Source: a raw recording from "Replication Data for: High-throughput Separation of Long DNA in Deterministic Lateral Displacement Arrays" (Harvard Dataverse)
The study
The authors drive purified, dye-stained DNA of several lengths by pressure through micropillar arrays that sort by size, and record where the DNA stream lies across the channel at inlet and outlet. There are no cells or enzymes; motion is passive polymer transport.

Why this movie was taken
It is one of many recordings made to compare DNA lengths, concentrations and flow speeds. Here phage lambda DNA (48.5 kbp, 117 µg/mL, the higher of two lambda concentrations) is viewed at the outlet region at 20 mbar, mean speed in the gaps about 330 µm/s. Sample enters along one side beside DNA-free buffer; which side in the image is not stated. Flow is inferred to run bottom to top. Grey is widefield fluorescence of YOYO-stained DNA; pillars are unstained (pitch about 18 µm, gaps 2.8 µm, row shift 1/50). 10x, 1.6 µm/pixel, field about 819 µm. 220 consecutive frames, 101.7 ms apart, 18.82-41.10 s of a 60 s recording; flow start unknown. With 100 ms exposures, moving DNA is blurred and apparent pattern motion may be aliased. Contrast is fixed, gamma 0.7.

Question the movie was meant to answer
How is the DNA distributed across the array width at the outlet at this pressure and concentration, and does that distribution change over time?

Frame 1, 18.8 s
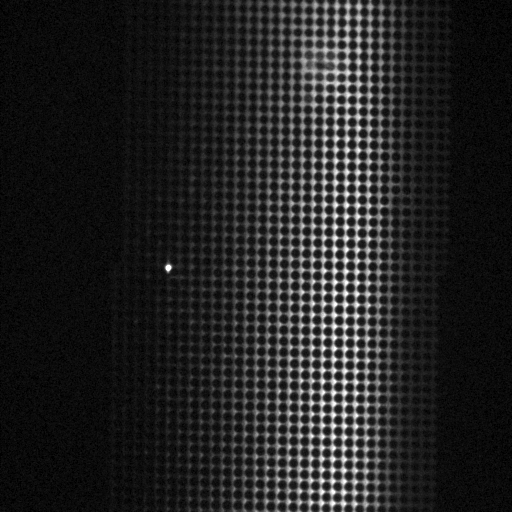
The system is a solution of purified lambda DNA, flexible 48.5 kbp coils roughly a micrometre or two across at rest, carried by pressure-driven buffer through a forest of pillars. Each pillar row is shifted slightly sideways. In such arrays, small objects follow the streamlines around pillars, while those above a critical size are bumped along the tilted pillar lines and displaced laterally. DNA complicates this because coils stretch and deform. The injected 117 µg/mL is about one to two times the concentration at which lambda coils begin to overlap in other work (50–100 µg/mL; PMC6465312, PMC10893274), so neighbours may couple. The experiment asks where the DNA ends up across the outlet, and whether that position holds.

The DNA already occupies an uneven, off-centre stream. YOYO signal peaks about 70% of the way from left wall to right, drops steeply toward the right wall, and fades through a long shoulder to the left. Some DNA has therefore spread, or been displaced unevenly, beyond the main stream. The pillar lines lean left of the channel axis by about 1/50 going downstream, so bumping carries DNA leftward; sample fed along the right side would fit, though it is not shown. A diffuse patch near the downstream end veils the pillars themselves, so it is probably an out-of-focus deposit. The isolated compact spot at left could be a DNA clump or a stained particle.

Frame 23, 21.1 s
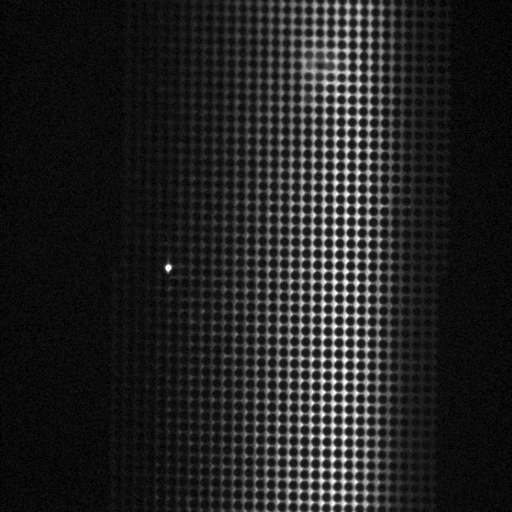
Flow carries the lambda DNA downstream while the stream as a whole holds its lateral distribution over these 2.3 s. Faint density ripples, a few percent or less in the core and larger in the sparse outer shoulder, move downstream in lanes right across the stream at roughly 75–115 µm/s, or some ten to fifteen rows in this time. These ripples are probably chance variations in how many coils share a lane, and they show that what looks like flicker is partly DNA in transit. The YOYO-bright lanes, the steep right edge and the long left shoulder keep their positions. So supply from upstream and washout downstream are nearly balanced, and any bumping, sideways spreading or coupling between coils gives the same time-averaged profile here. This steadiness does not tell us which of these made the shoulder, and 100 ms exposures would blur brief local fluctuations.

The compact spot at left stays fixed, so it is a trapped clump or particle, not DNA in transit. The downstream patch also stays put, as expected for a stationary, out-of-focus deposit or stain.

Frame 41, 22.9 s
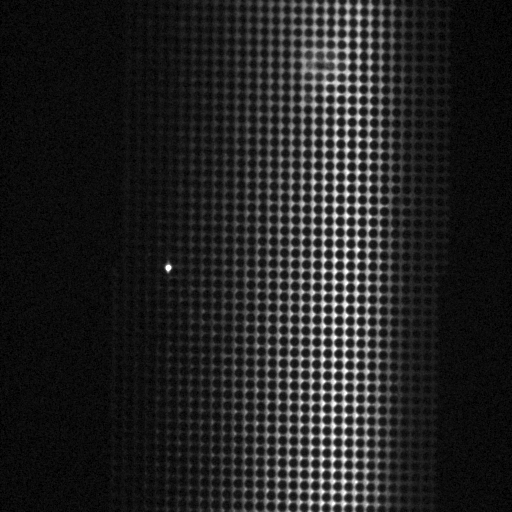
The DNA stream has kept the same lateral distribution for another 1.8 s, with the densest lanes, steep right edge and long left shoulder in place. Small density ripples keep moving downstream within the lanes at about 70–110 µm/s, so coils pass some eight to eleven rows in this interval and about 17 to 26 since the first frame. That is only about half of the 46 rows in view, so these frames do not yet show that the whole field has been refilled with new DNA.

In other work, concentrated DNA driven fast through pillar arrays forms device-scale waves, but flow looks laminar at low speed (PMC10893274). No such band stands out here, and the shoulder neither widens nor breaks up beyond the small patches that pass along it. Any coupling between coils is therefore probably too weak, too local or too fast to register at 100 ms exposures. The trapped spot and the downstream deposit both stay put, neither visibly growing nor shedding DNA.

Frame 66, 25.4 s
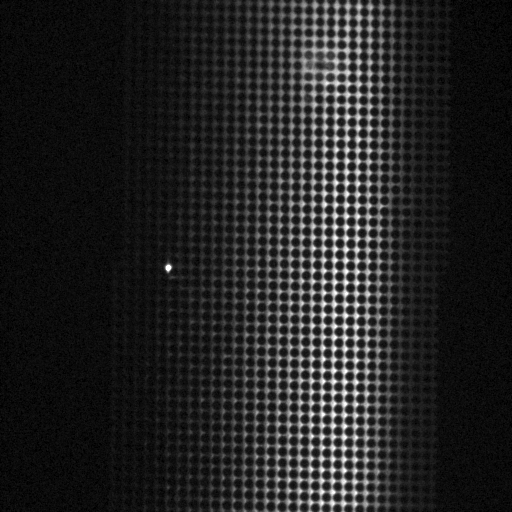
The DNA stream is still at a steady lateral distribution, with its dense core, steep right edge and long left shoulder all in place. Denser patches of DNA continue to pass along the sparse outer shoulder, the strongest about a fifth brighter than its lane's average, while the core varies by only a few percent. Such contrast would be expected where fewer coils share a lane. At the 70–115 µm/s of these ripples, coils have passed roughly 28 to 43 rows since the first frame, so most, but probably not all, of the DNA in view has been replaced by molecules from upstream. The unchanged profile therefore increasingly reflects steady supply and transport rather than the same DNA lingering in view.

The core and shoulder also sit slightly further right at the downstream end than upstream. The channel axis leans right in this view more than the pillar lines do, so this offset is the one expected of DNA following streamlines. DNA guided along the pillar lines would keep to its lanes instead. The trapped spot shows no clear growth or release, implying that any DNA capture there is slow compared with transit.

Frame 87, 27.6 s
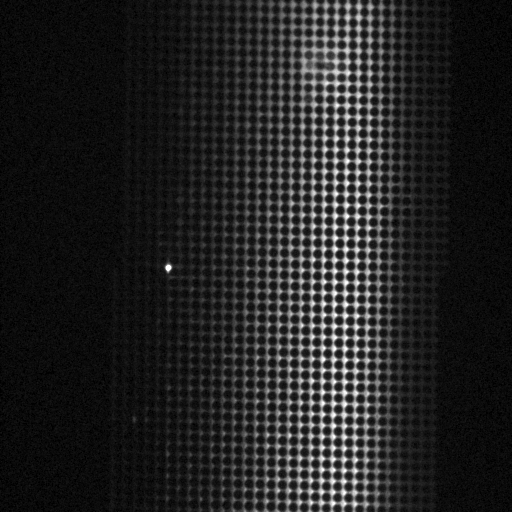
The flow is visibly carrying material downstream, while the lambda DNA stream keeps its lateral distribution. From about 26.5 s a faint compact speck, probably a small DNA clump or stained particle, advances in nearly even steps through the sparse region near the left wall. It covers about 110 µm in one second, or roughly six rows. This supports the inferred bottom-to-top flow, as do the fainter density ripples moving the same way in the stream itself. The speck is slower than the 330 µm/s gap speed, as expected if fluid slows in the wider spaces between rows: with 2.8 µm gaps and an 18 µm pitch, the average over the open area is about 115–120 µm/s. Its path is too short to separate bumping from following streamlines.

The ripples move at about 70–115 µm/s, so many coils lag the speck a little. They have passed some 37 to 57 rows since the first frame, roughly one whole field. The unchanged core, right edge and shoulder therefore now describe largely newly supplied DNA. The bright spot stays trapped, in contrast to the passing speck.

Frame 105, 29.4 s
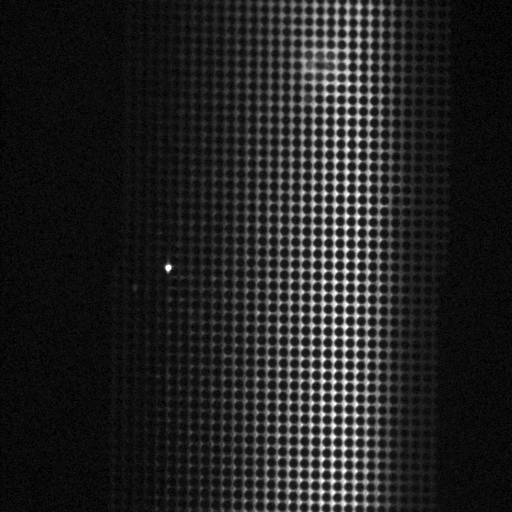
Flow carries the faint speck on at a constant rate while the lambda DNA stream keeps its distribution. The speck advances another 200 µm or so, about eleven rows, in 1.8 s; at about 113 µm/s this matches its earlier speed. Its even steps imply steady driving flow and no long holdups on pillars, unlike the trapped spot, which remains fixed.

The speck drifts right by only one or two micrometres. The pillar lines lean right in this view by about 1%, or 2–3 µm over this distance, and the channel axis by about 3%, or 9 µm. So far, then, the speck keeps to its pillar lane. That alone does not establish bumping, because a small object following streamlines also keeps its lane for many rows before switching.

At the ripples' 70–115 µm/s, DNA has crossed the field about one to one and a half times since the first frame, yet core and shoulder persist, probably because they are set further upstream. Both array edges step right by about one pitch at mid-field, consistent with the rightward-leaning axis that the core appears to follow.

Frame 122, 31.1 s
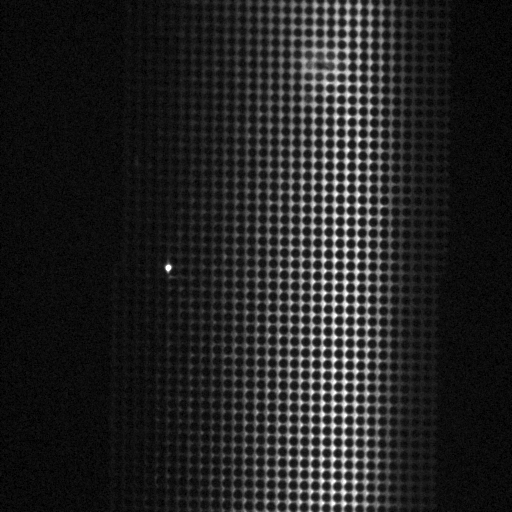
The flow keeps carrying the faint speck downstream past the trapped spot, and the lambda DNA stream does not change its lateral distribution. The speck covers about 200 µm, roughly eleven rows, in 1.7 s. Its speed of about 116 µm/s matches earlier values, so driving flow has stayed steady and any holdups on pillars are too brief to see.

The array offers a clearer test of its route. The pillar lines lean right in this view by about 1% and the channel axis by about 3%, the difference being the designed 1/50 row shift. Over the 23 rows since 27.6 s, an object guided along pillar lines would drift right about 4 µm, and one following the axis on average about 12 µm. The speck drifts about 4 µm, so it has stayed in one pillar lane. This fits bumping of a bulky clump, but only tentatively: an object following streamlines switches lanes just once per 50 rows and could look the same over 23, and wall effects remain. The core, by contrast, shifts right relative to the pillar lines by roughly half a lane to one lane across the field. That would suit DNA largely following the streamlines, but is unproven.

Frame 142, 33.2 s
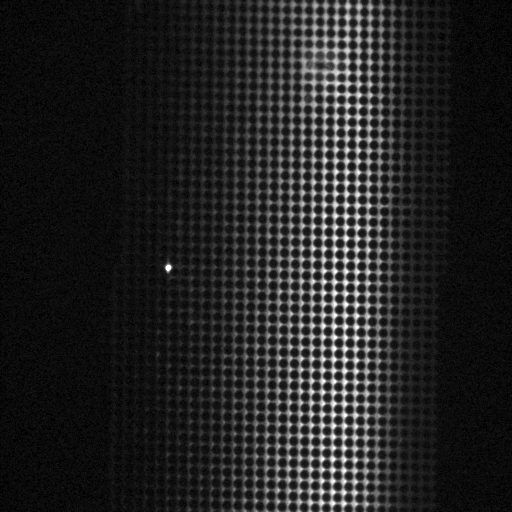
Flow carries the faint speck to the downstream end of the field while the lambda DNA stream holds its lateral distribution. The speck covers about 220 µm, some twelve rows, between 31.1 and 32.9 s; its speed of about 120 µm/s again implies steady driving flow. A second, fainter speck follows two lanes nearer the core at about 100 µm/s, so the first was not a lone event. At the 70–115 µm/s of ripples in the stream, DNA has replaced the contents of the field about one and a quarter to two times since the first frame. The core, right edge and shoulder stay in place, so upstream supply is stable.

The first speck stays in one lane for all of its roughly 45 visible rows. Small objects shift only within a 2.8 µm gap, then switch lanes about once per 50 rows, so one following the streamlines would probably have switched in view. Staying in one lane is therefore moderate evidence for bumping, though the nearby wall could also hold it in its lane, and it says little about the DNA coils. The bright spot stays trapped.

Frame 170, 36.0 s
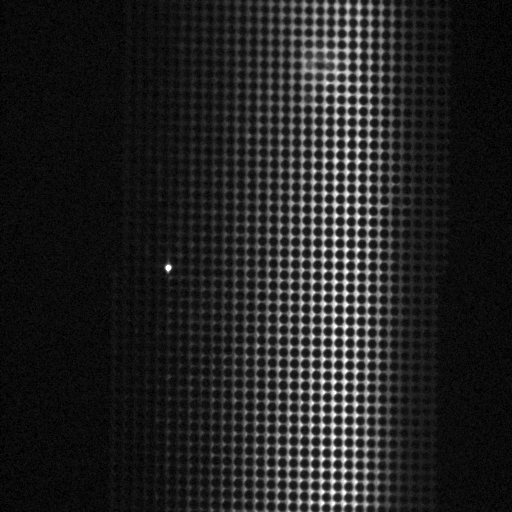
The lambda DNA stream keeps the same lateral distribution for another 2.8 s, with the core, steep right edge and long left shoulder in place. The second faint speck moves about 290 µm downstream, passing in the lane next to the trapped spot without being caught. DNA ripples cross another 12 to 18 rows, and the field's contents have been replaced roughly one and a half to two and a half times since the first frame. No broad band or sideways wander shows at this exposure; only small patches of denser DNA pass along single lanes of the outer shoulder.

From the peak, the DNA signal falls to a quarter within about nine lanes and to a tenth within fourteen on the left, but within about five and six lanes on the right. A free lambda coil diffuses at about 0.5 µm²/s in other work, so in the 7–11 s needed to cross the field it would wander only about 3 µm, less than one lane. Diffusion in view therefore cannot make the shoulder. Unequal displacement or pillar-driven dispersion upstream probably did, or the inlet stream was already broad.

The trapped spot stays put. Its saturated centre could hide changes, though its unsaturated rim holds steady.

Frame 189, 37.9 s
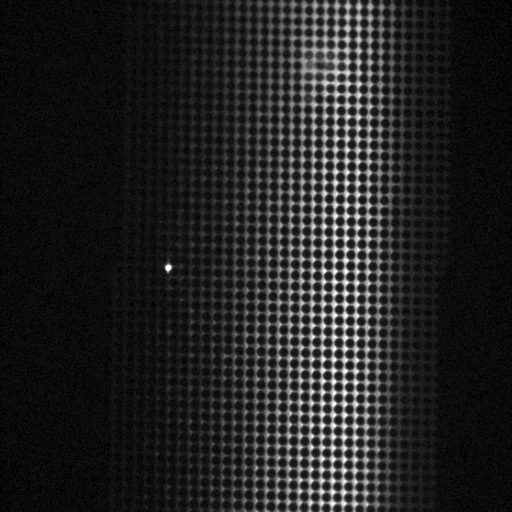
The lambda DNA stream holds its lateral distribution for another 1.9 s. The core, steep right edge and long left shoulder stay in place, although some eight to twelve rows of new DNA have passed as judged from the moving ripples. The second speck nears the downstream end, still in its lane. Over these 19 s, the outlet therefore shows a quasi-steady profile with no net lateral shift: the stream's centre stays within a few tenths of a micrometre.

A steady profile need not mean relaxed coils. In other work, lambda DNA in dilute, water-like buffer recoils in roughly 0.1 s, and crowding slows this, to 1.4 s at 400 µg/mL (PMC10893274). Shear in the 2.8 µm gaps is probably a few hundred per second, enough to stretch coils, and the next row arrives about 0.15–0.25 s later. Coils may thus reach each gap only partly recoiled, which would blur the size that decides between bumping and following streamlines and could help broaden the stream upstream. Individual coils are not resolved here, so this remains a guess.

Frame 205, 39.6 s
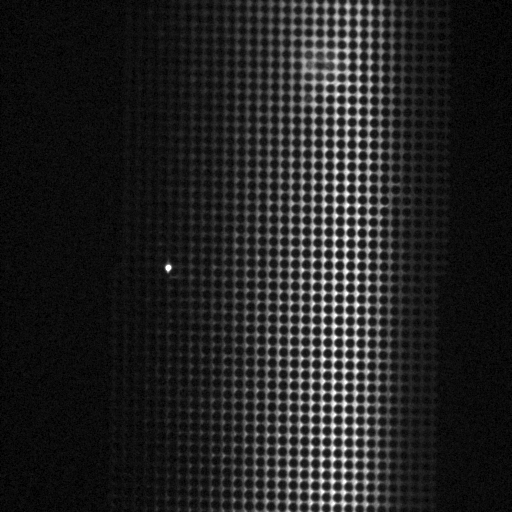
The lambda DNA stream kept its lateral distribution for another 1.7 s, with the core, steep right edge and long left shoulder all in place. At the speeds of the moving ripples, some seven to eleven more rows of DNA have passed, bringing the total since the first frame to about two to three field lengths. Upstream supply and sorting thus still deliver DNA to the same lanes. One or two lanes far out in the shoulder have thinned by roughly a tenth since the start, so the stream's sparse fringe is a little less steady than its core.

In other work, lambda coils begin to overlap at about 50–100 µg/mL (PMC6465312, PMC10893274), so the injected sample was at most modestly crowded. Spreading along the array would dilute the shoulder below overlap, so coupling between coils here is probably strongest in the core. Yet the core shows the weakest ripples, a percent or two against 5–7% in the outer shoulder. That is opposite to what elastic coupling would predict and fits chance variation among fewer coils.

Diffusion within the field remains far too slow to explain the shoulder. The trapped spot has not moved.

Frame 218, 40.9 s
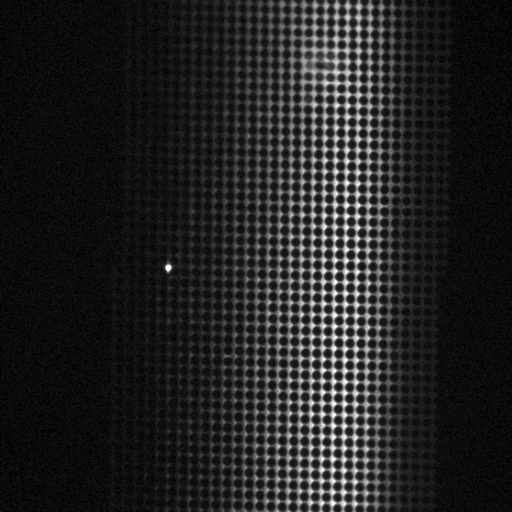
The lambda DNA stream ends the recorded stretch in the lateral distribution it had at the start: a dense core right of the array's middle, a steep right edge and a long left shoulder, all in place over these last 1.3 s. Across 22 s the outlet therefore receives DNA in a stable, asymmetric profile. The half-height edges hold to within a micrometre or two and total DNA signal to within 1%. The only departures are small downstream-moving patches and slight thinning of one or two lanes in the outer shoulder; no broad band or pulse is visible at this exposure.

DNA in the core moves too, with ripples at about 95–100 µm/s, slightly slower than in the inner shoulder at about 110 µm/s. Crowded DNA thickening its buffer could cause this, though the ranges overlap. Outer-shoulder DNA often moves at only 70–80 µm/s, which crowding cannot explain; those coils may run closer to pillars or to the channel floor and roof.

A small bright streak beside one pillar in the shoulder stays put, probably DNA snagged there, like the trapped spot. Neither visibly disturbs the stream. Whether bumping, pillar-driven dispersion or a broad inlet stream set this profile cannot be decided without the inlet profile.

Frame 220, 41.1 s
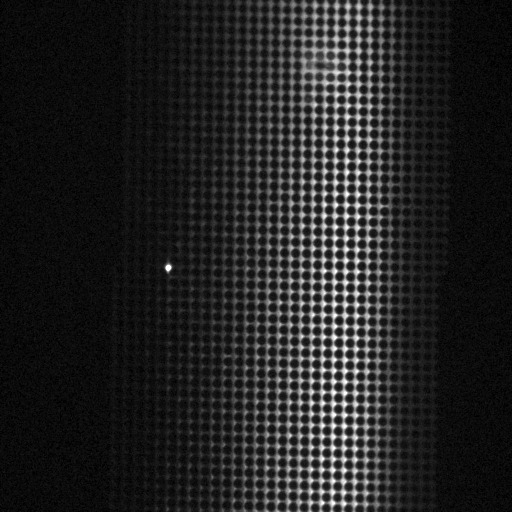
The lambda DNA stream does not visibly change over these last 0.2 s: the core, steep right edge, long left shoulder, trapped spot and snagged streak all hold their places. At the speeds seen earlier, DNA would advance about 15–23 µm, little more than one row, so this interval alone is too short to test stability. Each 100 ms exposure also averages over roughly half a row's travel or more, hiding the stretching and recoil of individual coils.

Beyond the steep edge, dim YOYO signal outlines pillars out to the right wall, at about a tenth of the peak six lanes out and 5–6% near the wall, and falls to nothing outside the array. The DNA stream therefore has a weak tail on that side too, since glow from the bright core alone would not stop at the wall. Whether the last lane or two hold moving DNA or stain on the surfaces is unclear.

My 40.9 s summary holds only for this 22 s extract: the outlet profile is asymmetric and quasi-steady here, but the recording runs to 60 s, so slower drift remains possible.

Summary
Pressure-driven buffer carries YOYO-stained lambda DNA through tilted pillar rows. In such arrays, small objects follow the streamlines while larger ones are bumped along the pillar lines; flexible coils may stretch and do either. At 18.8 s DNA already occupies an asymmetric stream, with a dense core about 70% of the way across from the left wall, a steep right edge and a long left shoulder. Throughout, faint density ripples move downstream in nearly every lane at about 70–115 µm/s, showing that the DNA itself is in transit. From about 26.5 to 33.2 s a faint speck, probably a DNA clump or stained particle, crosses the field at 110–123 µm/s, close to the expected mean fluid speed, and a second follows from about 30.6 to 38 s at about 100 µm/s. The DNA in view is thus replaced about two to three times by 41.1 s. Through all this the stream keeps its shape, so steady upstream supply and transport probably maintain it. A bright spot in the sparse left region stays trapped throughout.

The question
DNA reaches the outlet mostly right of the array's middle. From its peak the signal falls to half, a quarter and a tenth within about 6, 9 and 14 lanes on the left, but about 3, 5 and 6 on the right, where a dim tail reaches the wall. The half-height edges hold to within 1–2 µm, the stream's centre to a few tenths of a micrometre and total signal to within 1%, so there is no lateral drift, widening or broad band. One or two lanes far out in the shoulder thin by roughly a tenth, and small patches of denser DNA pass along it. The movie answers clearly for this 22 s stretch, but only partly overall. It omits the rest of the recording, and 100 ms exposures could hide fast fluctuations. Without the inlet profile, it cannot show how far DNA was displaced or by which mechanism.

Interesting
The stream's edges are unequal. Diffusion within the field is far too slow to make the left shoulder. The pillar lines tilt left of the channel axis going downstream, so bumping would carry DNA toward the shoulder side; coils may have been displaced unequally upstream, or the inlet stream may have been uneven. Within the field the core itself mostly follows the axis rather than the pillar lines, whereas the first speck keeps to one pillar lane for about 45 rows. The asymmetry is certain, its cause is not. Linear intensity profiles at the inlet and several downstream positions, across pressures, would separate these.

The DNA shows no broad waves, although in other work concentrated DNA forms them at high flow speed (PMC10893274). Local brightness in the stream varies by only about 1.5%, against about 6% in a recording at the same concentration driven at 1000 mbar. Coupling between coils is probably too weak at this speed, and the injected sample is only about one to two times the overlap concentration. I am fairly sure no slow, large bands occurred. The remaining ripples are strongest where DNA is sparsest, which fits chance variation in coil number. Millisecond exposures over a range of pressures would test this.

A bright spot stays trapped throughout, and a small streak beside a shoulder pillar also stays put, possibly snagged DNA. Capture could slowly foul the array. In recordings at 1000 and 2000 mbar, a spot at the same place is drawn out along the flow, so it is probably soft, tethered material such as DNA. Its identity is still a guess. DNase treatment and unsaturated, longer imaging could show whether it is DNA and grows.

